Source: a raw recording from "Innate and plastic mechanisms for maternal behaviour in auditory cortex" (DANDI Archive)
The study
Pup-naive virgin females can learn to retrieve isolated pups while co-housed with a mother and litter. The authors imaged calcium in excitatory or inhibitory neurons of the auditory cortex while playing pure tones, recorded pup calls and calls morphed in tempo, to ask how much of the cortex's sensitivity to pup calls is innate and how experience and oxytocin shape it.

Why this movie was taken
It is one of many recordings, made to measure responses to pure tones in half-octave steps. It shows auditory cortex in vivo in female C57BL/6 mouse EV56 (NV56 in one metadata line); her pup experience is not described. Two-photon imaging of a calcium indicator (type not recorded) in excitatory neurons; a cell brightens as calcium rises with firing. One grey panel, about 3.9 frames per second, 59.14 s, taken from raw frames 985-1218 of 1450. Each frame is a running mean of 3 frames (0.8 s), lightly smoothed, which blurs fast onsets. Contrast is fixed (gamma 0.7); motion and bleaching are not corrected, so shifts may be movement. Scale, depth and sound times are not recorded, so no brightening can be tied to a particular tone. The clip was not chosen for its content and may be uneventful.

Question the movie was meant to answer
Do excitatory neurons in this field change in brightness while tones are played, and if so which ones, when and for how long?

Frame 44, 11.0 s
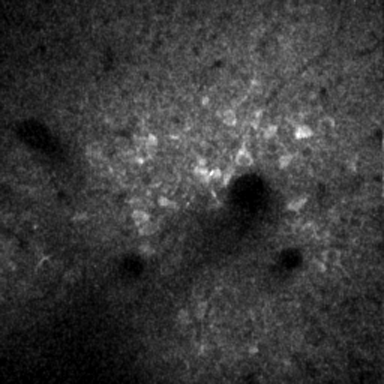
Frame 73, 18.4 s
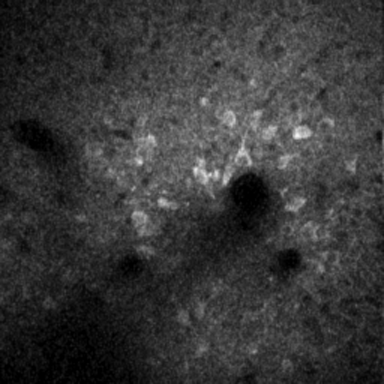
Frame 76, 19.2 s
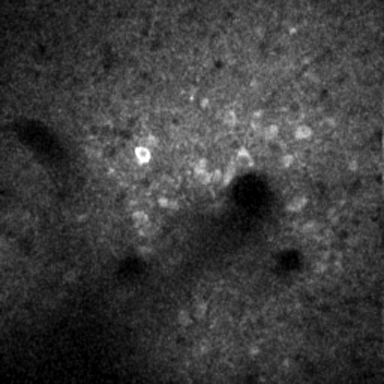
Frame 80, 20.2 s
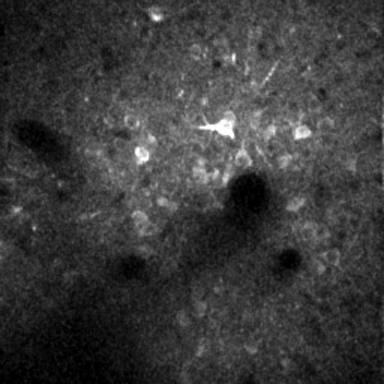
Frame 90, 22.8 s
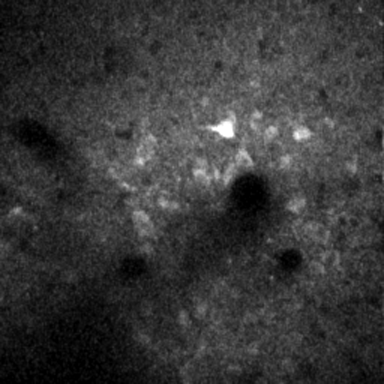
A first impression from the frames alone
Three separate neurite segments light up together in all four events, suggesting one hidden neuron's arbor. Seen: at about 11.0-11.8, 16.9, 36.4 and 48.9 s the beaded process and the neurite below it brighten. A small horizontal segment well away from them, not described in the notes, brightens at what looks like the same place each time. It is not evident in the sampled quieter frames at 13.3, 15.1, 18.4-23.6, 30-34 and 52-59 s. The pyramidal cell beside the beaded process barely changes. Established: spikes that back-propagate admit calcium into many branches at once, whereas local synaptic events need not. Inference: these are probably parts of one dendritic tree whose soma is off-plane, which makes purely local input less likely. Two co-active neurons, or an axon and a dendrite, remain possible.

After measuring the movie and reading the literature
Scattered bright threads probably belong to one neuron
In the hearing cortex of one live mouse, three separated bright bits of nerve-cell branch flashed together in 8 of 10 flashes seen across two recordings, usually with four more bits, so they are probably parts of one neuron lying mostly outside the imaged slice.

What could not be tested comes first: there is no z-stack to trace the pieces, no sound timing to remove shared drive, and no raw frames to measure lags. The claim concerns one probable neuron in one mouse.

An excitatory neuron is a tree and a two-photon plane is a thin slice through it. Branches crossing the slice look like unrelated bright bits. If they belong to one cell, they should flash together whenever the whole cell is active.

The three reported segments do so in all four main-movie events, peaking within a frame of each other [8]. Four more pieces join, seven of seven each time [28]. The second recording of the same field, with different sounds, is an independent test because the regions were fixed beforehand. There the three segments rise together in four of six events, giving eight of ten overall. All seven pieces exceed z 3 at frames 50, 93 and 211, and six at 170 [28]. The mean correlation is 0.72 and 0.73; the same pattern moved elsewhere never exceeds 0.06 [14].

Two events do not fit cleanly. At frame 217 the core, the neurite and one dot rise again while four pieces, including the horizontal one, do not. At 231 the core is still decaying and its new rise is small [28]. The view changes at 217: bead and neurite become one continuous, soma-like body with a process [24]. This shows that those two pieces are joined, and suggests a focus shift that could hide the others, although a texture test did not prove defocus [19]. In the main movie the neurite region also brightens alone at frames 157 and 178, where a different blurred object enters during movement [8,15].

Could separate neurons do this? Among 2,555 pairs of other bodies, the best kept r 0.64 in both recordings; 17 of 21 fragment pairs exceed it, four do not [28]. No other body follows the set. I put one neuron at about 90%. Back-propagating spikes are the natural cause, given published work, but were not tested here, nor was dendrite against axon.

Processing did not create the pattern. The 3-frame mean blurs time and can hide lags below about half a second, but cannot make distant places flash together selectively. Smoothing of 0.6 px cannot link pieces tens of pixels apart. The excerpts cover 234 of 1450 and 234 of 1620 raw frames [3], so independent brightening elsewhere is not excluded. A single plane is why the pieces look separate.

The result is ordinary. The nearest opened paper shows branches of one neuron correlating at 0.92 in awake cortex [21]; another groups scattered pieces by correlation as routine [25]. Nothing of principle is new. The source paper's text was unavailable [13].

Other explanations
(1) Two or more co-active neurons, for example tone-driven or coupled: ~8%. For: sound times unknown; 2 of 10 events incomplete, with core and distal pieces separating at 217; some pairs of other bodies reach r 0.64 in both recordings [28]. Against: 17 of 21 fragment pairs exceed that; the set recurs under two sound protocols; no other body follows it. (2) Axial motion creating the flashes: <1%. Registration correlation at main events is 0.88-0.90, shifts <1 px, motion correlations |r|<=0.32 [8]; motion does explain the neurite-region signals at 157 and 178 [15] and may explain the missing pieces at 217. (3) Independent local synaptic events: <2%; they would not give 7 of 7 pieces in 7 of 10 events. (4) Some dots being axon: possible, still one cell; untested. (5) Selection bias or chance: excluded by held-out events, random windows, translated pattern and the second recording [11,14,28].

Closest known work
Nearest: PMC6974354 (passages opened [21]): in awake mouse V1, apical tuft branches of one L5 neuron seen in one plane correlate at r 0.92, against 0.13 for another neuron in its example; branch-specific events <3%. Same: disconnected pieces of one cell co-fire. Differs: sparse labelling, traced branches, 120 Hz, another area. PMC6821494 (passages opened [20]): in motor cortex most dendritic transients coincide with global events; almost no independent activity in L2/3. Differs: soma or trunk imaged too. PMC12121936 (passages opened [25]): one structure can appear as disconnected, distant ROIs; groups them by correlation, shown on CA3 axons in CA1. PMC8979587 (passages opened [23]): bAP-evoked calcium can fail in some L2/3 branches, relevant only to the incomplete events. PMC9233502 (abstract only [26]): tuft and basal dendrites of L2/3 auditory cortex neurons after fear conditioning. Left as new: nothing of principle; only this cell in this recording.

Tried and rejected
Bead-seeded correlation map: same pieces, but its circular-shift null was contaminated by overlapping events (maximum 0.94), so not used for significance [9]. Automatic search for scattered co-firing groups: groups in all three movies [19], those in rec_15980746 resting on one or two events or on non-coincident peaks [27]; high r alone is not proof. It recovered four of the seven pieces as a group in the main movie and only three in rec_15980612 [19]. Candidate (132,300): a separate bright structure with unrelated activity [8]. Decay comparison with cell (250,145): normalisation misaligned, ignored [11]. Texture test for defocus at 217: inconclusive (0.80-0.84 with other windows) [19]. My earlier statement that all pieces join in 4 clear events of rec_15980612 is withdrawn: it is 3 with all seven and 1 with six, at z>3 [28]. The outside-event count in [28] masks 24 frames after each event, so the neurite rise at 157 comes from [8].

